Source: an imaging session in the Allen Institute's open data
# One corner of visual cortex follows the running mouse

Running is usually said to turn up the volume in a mouse's primary visual cortex (V1). In this mouse it did: at four sites recorded together, excitatory neurons answered their favourite patterns almost twice as strongly when the animal ran. One site did something more. Its deeper neurons tripled their average activity during running even when the screen was blank, and fell back within a second when the mouse stopped. During the first long run, eight neurons there were intensely active for about two minutes, an episode that the short sprints afterwards did not bring back.

The session also shows a small group of neurons that are busiest when the screen is empty, and a mouse that brakes for one kind of pattern and narrows its pupil for another. All measurements come from one animal on one day. Other work is cited as such, and the mechanisms offered are interpretations.

## The circuit and the experiment

Layer 2/3 of V1 receives visual signals from layer 4 and the thalamus and sends its output to higher visual areas. Its excitatory pyramidal neurons also receive feedback from other cortical areas and chemical signals of arousal. Local inhibitory cells hold them in check. The whole sheet forms a map, so each patch of tissue looks at its own part of the visual field.

In this four-month-old female, excitatory neurons of the upper-layer Cux2 class made the calcium indicator GCaMP6f. Activity is given as ΔF/F, the percentage rise in a cell's fluorescence above its resting level, which is an indirect measure of firing. A two-photon microscope followed 585 active neurons for 68 minutes, about 9.5 times a second. They lay at four sites, each 400 µm across and each imaged at a shallow level (130–150 µm) and a deeper one (230–250 µm).

The mouse was head-fixed on a running disc and had no task. For ten minutes, small striped patches flashed across a screen. Then came 1,500 large drifting gratings, each shown for one second and followed by 1.25 seconds of grey. The 100 different gratings combined four directions, five stripe widths (0.02 to 0.32 cycles per degree, coarse to fine) and five drift rates (1 to 15 Hz). The mouse ran through 56% of them, typically at 47 cm/s.

The basic visual properties were ordinary. Responses began within about a tenth of a second. Three quarters of the neurons (438) were tuned, meaning that they reliably responded differently to different gratings. A typical tuned cell reached half its best response for only four of the hundred. The patches revealed a receptive field, the region of screen a cell answers to, in 270 neurons. The sites are named here for where those fields lay: centre, upper right, lower right and lower left. With the usual arrangement of this apparatus, lower left is low and towards the nose, a part of the map that may lie close to V1's border with higher visual areas.

## 1. Neurons at one site signal running on a blank screen

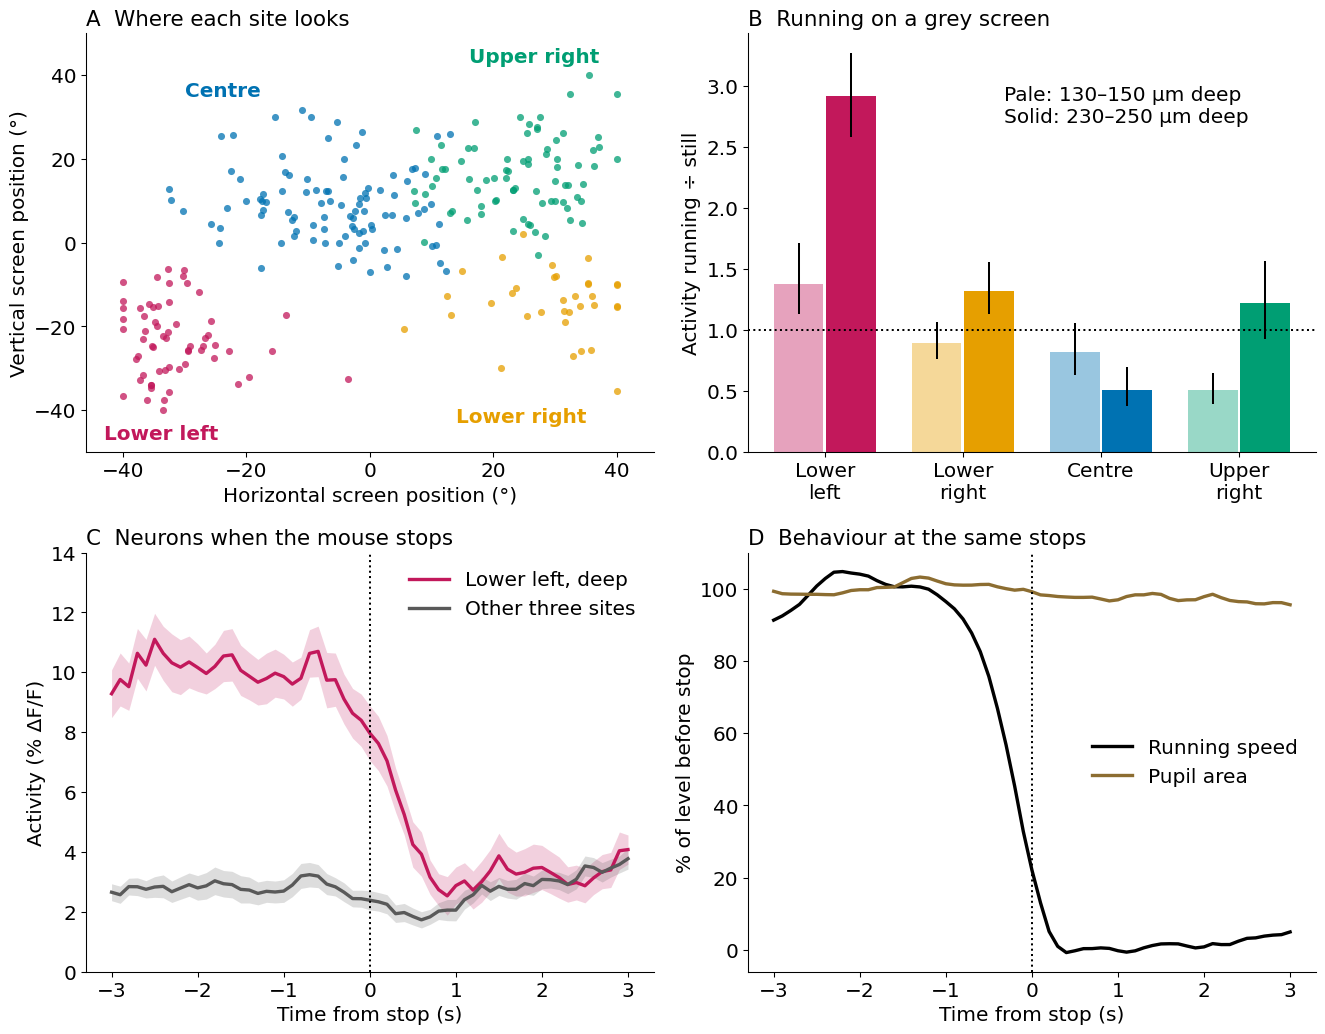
The four sites look at different parts of the screen (A), and running affected them differently (B). During the grey intervals, the 87 deeper neurons of the lower-left site averaged 3.4% ΔF/F when the mouse was still and 10.0% when it ran. That is a 2.9-fold rise, with a 95% interval of 2.6 to 3.3. The neurons 100 µm above them rose only 1.4-fold, and at the other sites the ratio lay between 0.5 and 1.3.

Running significantly raised the activity of 37 of those 87 cells (43%), against 8% of all other neurons, about half of which dimmed slightly instead. Ten cells supplied two thirds of the increase, but the remainder still rose 1.7-fold. The signal was graded: 7.4% below 25 cm/s, 9.4% at middling speeds and 11.7% above 50 cm/s. These cells had not given up vision, since 30 of the 37 were tuned to gratings.

The neurons followed movement much more closely than arousal. At 36 abrupt stops, their activity fell from 10% to 3% within about a second (C). The pupil, a common index of arousal, shrank by only 3% (D). When the mouse stood still with a wide pupil, the cells stayed near their resting level.

Movement of the brain is an unlikely cause. Large calcium transients also tripled, while the neuropil, the mesh of fibres around the cells, did not brighten. The effect was about equal in each third of the grating period. The apparent fall at the centre and upper-right sites is less secure, because large transients did not decline at the centre and fell by only about a quarter in the shallow upper-right cells. Changes in blood volume can alter two-photon fluorescence (Yogesh and colleagues, 2025, eLife) and may account for part of the dimming.

Two mechanisms are plausible. The site may receive an unusually strong motor or bodily signal. A preprint reports that layer 2/3 neurons sensitive to running during visual stimulation cluster beneath zones of input from higher-order thalamus and motor cortex (Meier and colleagues, 2025, bioRxiv). Alternatively, the neurons may see the running. Cells that look low and forward are well placed to catch the turning disc or the paws. Either input would grow with speed and cease at a stop. Another study found V1 excitatory neurons largely unresponsive to running in darkness (Pakan and colleagues, 2016, eLife), which gives the visual explanation some weight. This session had no dark period to decide between them.

## 2. Eight neurons are intensely active for two minutes

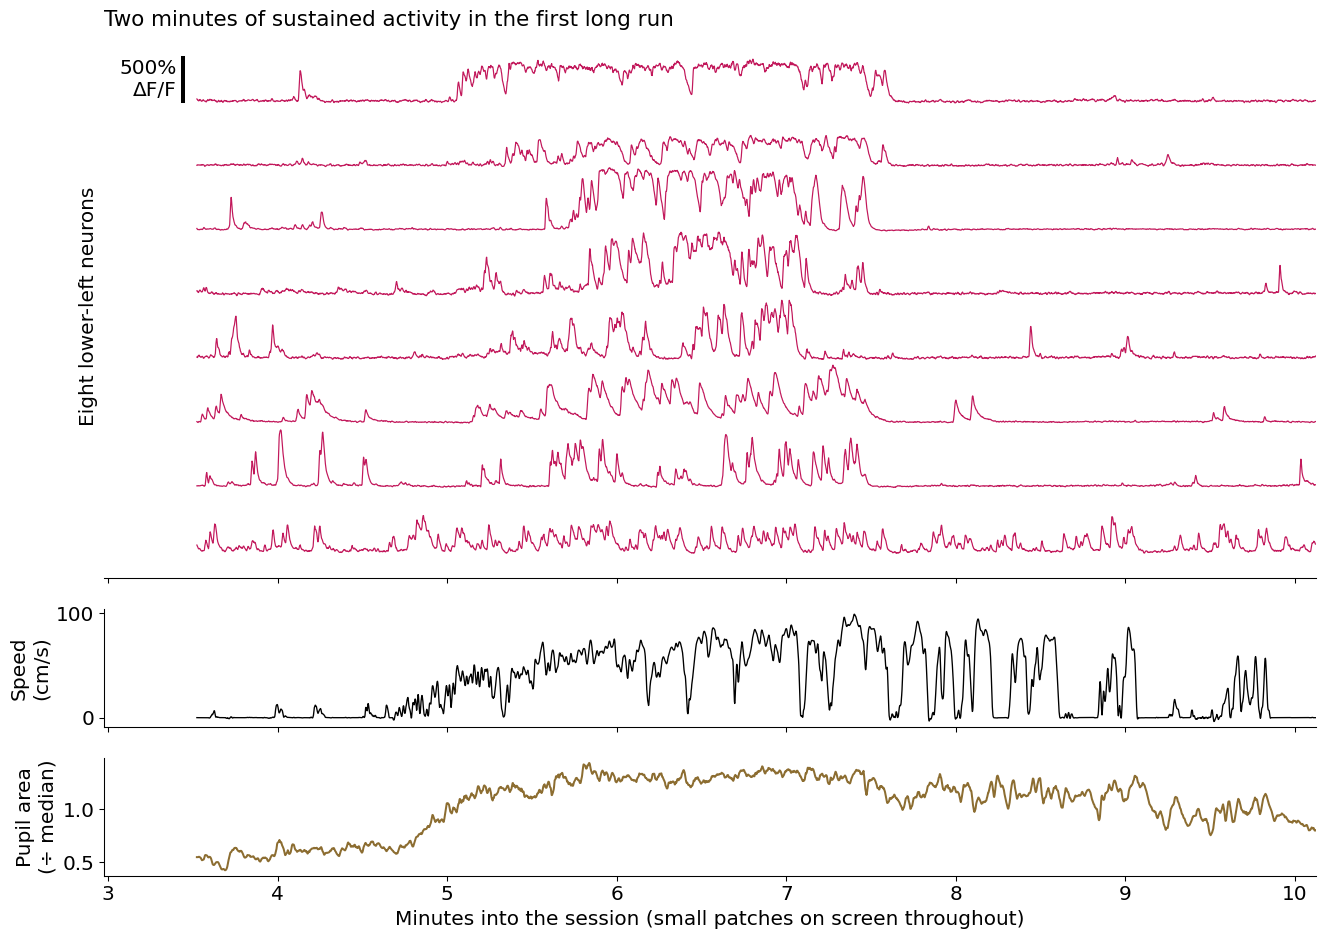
About five minutes into the session, the mouse began its first long run. Neurons at the lower-left site joined in one after another, and the group stayed highly active for roughly 135 seconds. Over the central 100 seconds, eight cells each averaged more than 100% ΔF/F, and together they averaged 263%. Three stayed above 100% for 50 to 81 seconds without a break, while the others fired in repeated bursts. Only one of the 419 neurons at the other three sites averaged more than 100%.

The eight were scattered over both depths and up to 400 µm apart. The typical neighbour took no part, averaging 2% both in the episode and in other fast running. The eight were picked for being active at this time, but no other stretch of equal length had more than four such cells at the site.

Running mattered, because their activity dipped when the mouse faltered. Yet speed was not sufficient. In the next few minutes the mouse made runs averaging 66 cm/s in front of the same patches, and the eight averaged just 11%. Those runs each lasted under 20 seconds, however, and the pupil was about 12% smaller. At other moments matched for speed, pupil size and horizontal gaze, nearly all of them among the large gratings, the cells averaged 49%. The episode ended at about the time of the first large eye movement in more than two minutes, and the long run itself ended some eight seconds later.

Some mice of this genotype have epileptiform events, but those are brief, repeating and widespread (Steinmetz and colleagues, 2017, eNeuro). This episode was long and confined to a few cells, all of which produced large transients again later. It does not resemble those events, although no electrical recording was made.

One guess is that a steady gaze and posture held something moving inside these cells' receptive fields. Another is that prolonged running brought enough acetylcholine or noradrenaline to support persistent firing. The full episode may have failed to recur for a simple reason: all later long runs took place among large gratings, and those gratings suppressed six of the eight cells.

## 3. Running strengthens visual responses at every site

The familiar effect of running was much more evenly spread. Tuned neurons answered their preferred grating with 38% ΔF/F during running and 21% during stillness, measured on trials not used to choose that grating. The gain was between about 1.6 and 2.2 at all four sites.

The population also became more informative. A single trial's activity identified which of the 100 gratings had appeared 68% of the time during running and 48% during stillness, where guessing would give 1%.

This agrees with earlier work (Christensen and Pillow, 2022, Nature Communications). The usual explanation is that VIP interneurons, which are active during running, inhibit somatostatin interneurons and so release pyramidal cells. That account is disputed (Pakan and colleagues, 2016), and no interneurons were recorded here. What this session adds is a separation. Running amplified visual responses everywhere, but strongly raised average blank-screen activity in only one place, which suggests two different routes.

## 4. A small group of neurons prefers the empty screen

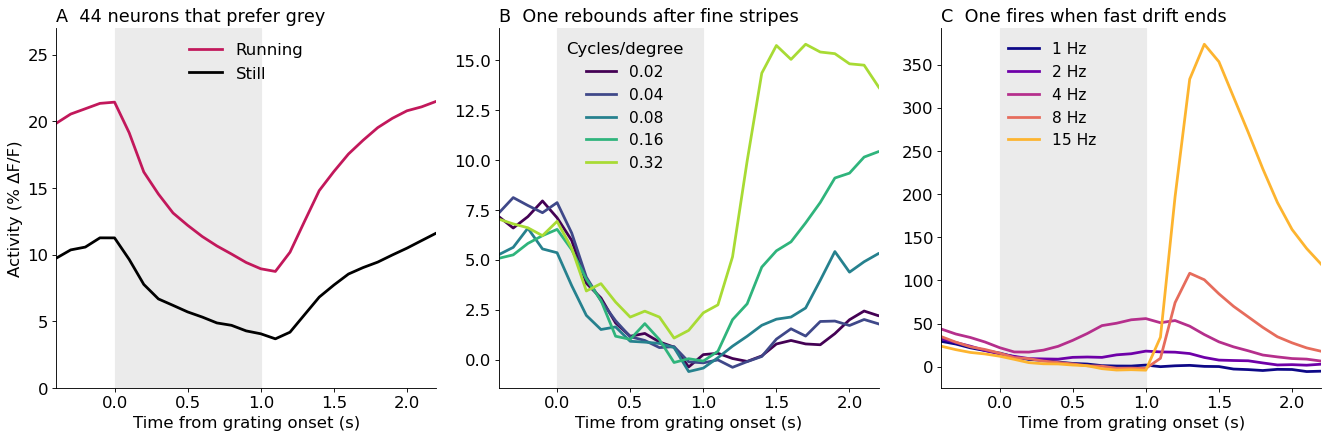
Forty-four neurons (7.5%), found at all four sites, were consistently suppressed by gratings. Their activity began to fall within 0.2 seconds of onset and dropped from 16% to 7% by the end of the grating. It recovered over the following second (A; shading marks the grating). The drop was present in their uncorrected fluorescence, so it was not produced by subtracting a brightening background. Cells suppressed in one half of the trials also fell in the other half.

Though few, these cells supplied 39% of all the activity recorded during the grey intervals. That share partly reflects how they were found, since only an active cell can show suppression. It still means that what looks like the background activity of this layer comes disproportionately from cells that a pattern turns down.

Running doubled their average activity on grey. It significantly excited 27 of the 44, compared with 9% of other neurons. Thirteen of the 44 lay deep at the lower-left site, where they rose about fivefold and supplied some 60% of the running signal described above. The rest rose only 1.4-fold, although half of them were significantly excited.

The group's activity on grey was more than a passing rebound. In the last 25 seconds of the recording, well after the final grating and with the mouse still, one cell climbed to about 560%. The others averaged 8%, close to their 9% in the brief grey intervals during stillness and well above their 3% at the end of a grating.

Their behaviour resembles that of VIP interneurons, which are excited by running and suppressed by high contrast. Layer 2/3 is also known to contain many pyramidal cells that prefer low contrast (Millman and colleagues, 2020, eLife). A likely mechanism is that large, strong gratings recruit somatostatin cells, which shut down a steady drive to these neurons. The cells could equally inherit their suppression from the retina or thalamus.

## 5. Some neurons report a grating after it has gone

The recovery from suppression carried information. In 26 of the 44 suppressed cells, activity 0.6 to 1.2 seconds after the grating depended, usually modestly, on its stripe width or drift rate. This held after allowing for running, pupil size and how far the cell had been suppressed. The neuron in panel B, one of the clearest, was nearly silenced by every stripe width. Afterwards it rebounded to 15% if the stripes had been the finest, and to only 1.5% if they had been the coarsest.

A prompt rise at the end of a grating was rare, appearing reliably in about 20 neurons (3–4%). The most extreme is shown in panel C. This deeper cell at the upper-right site was silent while coarse stripes drifted at 15 Hz. When they vanished it burst, peaking 0.4 seconds later. The response averaged about 340% after 15 Hz, 90% after 8 Hz and nothing after 1 Hz. It appeared on 86% of the 120 fast, coarse trials, and it persisted at about half its running size when the mouse stood still. The same cell responded at the onset of the finest gratings.

Such a neuron could be receiving inhibition tuned to fast, coarse motion and rebounding when that inhibition lifts. Adaptation earlier in the visual pathway could do the same, and a small brightness change of the monitor after rapid flicker cannot be excluded. In each case the grey interval is not a neutral baseline, because some cells are still describing the previous stimulus.

## 6. Preferred stripe width differs between sites and depths

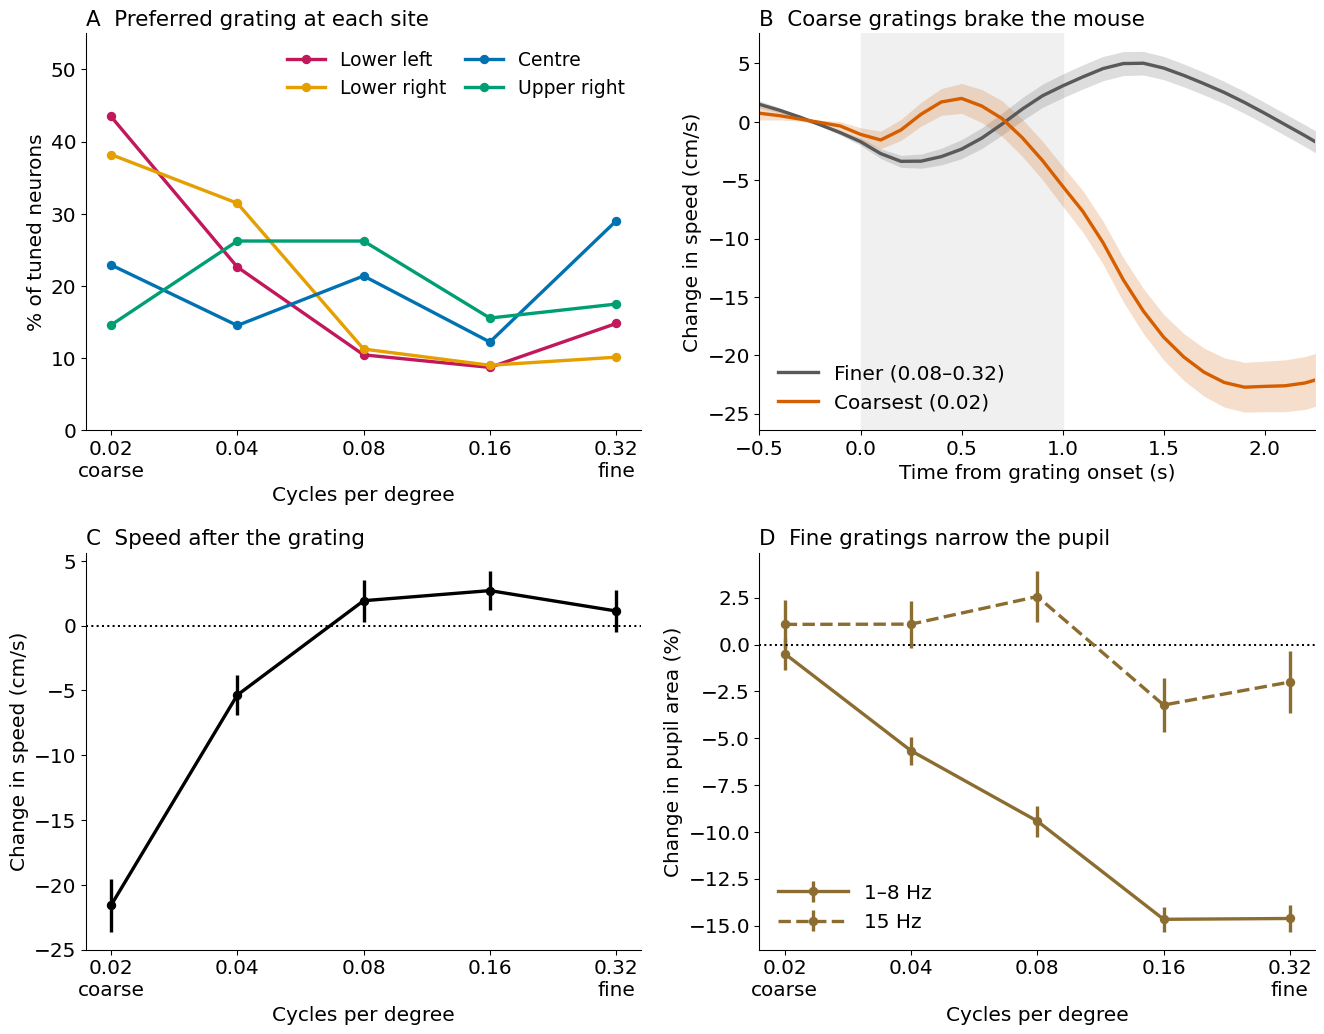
At the two sites that look at the lower screen, 68% of tuned neurons preferred one of the two coarsest gratings. At the centre and upper-right sites, 39% did (A). The difference held when the mouse stood still (62% against 35%), at both depths, in both halves of the session and in uncorrected fluorescence.

Depth mattered about as much. At the centre site, 65% of shallow tuned cells preferred coarse stripes, against 28% of the cells 100 µm below. Both lower sites leaned the same way. The upper-right site did not, although it had only 15 deeper tuned cells. Across all sites, 39% of shallow and 19% of deeper tuned neurons preferred patterns moving at 100 degrees per second or faster.

A preference for coarse patterns low in the visual field would suit the nearby ground that passes under a running mouse. It could arise from regional differences in retinal input. The difference with depth could reflect separate thalamic streams reaching the top and bottom of layer 2/3. Both ideas are guesses, and the evidence for a smooth map is weak. Within a site, cells with lower receptive fields did not prefer coarser stripes, and the shallow centre cells were nearly as coarse-tuned as those of the lower sites. The lower sites also look towards the edges of the mapped screen, where viewing geometry may alter the stimulus.

## 7. Coarse gratings brake the mouse and fine ones narrow its pupil

The mouse was not an indifferent viewer. When the coarsest grating appeared during a run, the animal lost 22 cm/s from a starting speed of about 52, measured 1.5 to 2.2 seconds after onset (B, C). After the three finest gratings it gained 2 cm/s. It came to a near halt on 37% of 132 coarse trials, against 13% of 403 finer ones. Braking followed all four directions of motion. It did not habituate, measuring 21, 20 and 25 cm/s in successive thirds of the grating period.

The timing depended on drift rate. Coarse stripes at 15 Hz slowed the mouse while they were still on the screen. Those at 1 to 4 Hz produced a brief acceleration, and most of the braking came after they had gone.

The pupil had the opposite preference (D). Its area shrank by 15% for the two finest gratings at 1 to 8 Hz, but by under 1% for the coarsest and by only 3% for fine gratings at 15 Hz. Fine stripes narrowed it whether or not the mouse was running. A single startle or arousal response would not easily produce two such different tunings.

The recorded neurons gave no sign of controlling the brake, although a weak influence could have been missed. Once the stripe width, drift rate and current speed were known, their activity did not predict how much the mouse would slow after a given coarse grating. The superior colliculus, which can interrupt locomotion in response to large visual events, is a plausible route. The pupil may be following retinal contrast signals, although the screen's true brightness was not available to check.

## What the session says about layer 2/3

Neurons of one genetic class shared a common gain during running, but differed sharply in what they did between stimuli. Most were quiet, a few dozen were active until a pattern suppressed them, and one patch, led by some of those same cells, followed the animal's speed. A recording at the centre site alone would have missed that patch entirely. Whether it carries an internal movement signal or simply sees the mouse's own motion is the main open question, and recording the same cells in darkness would test it.

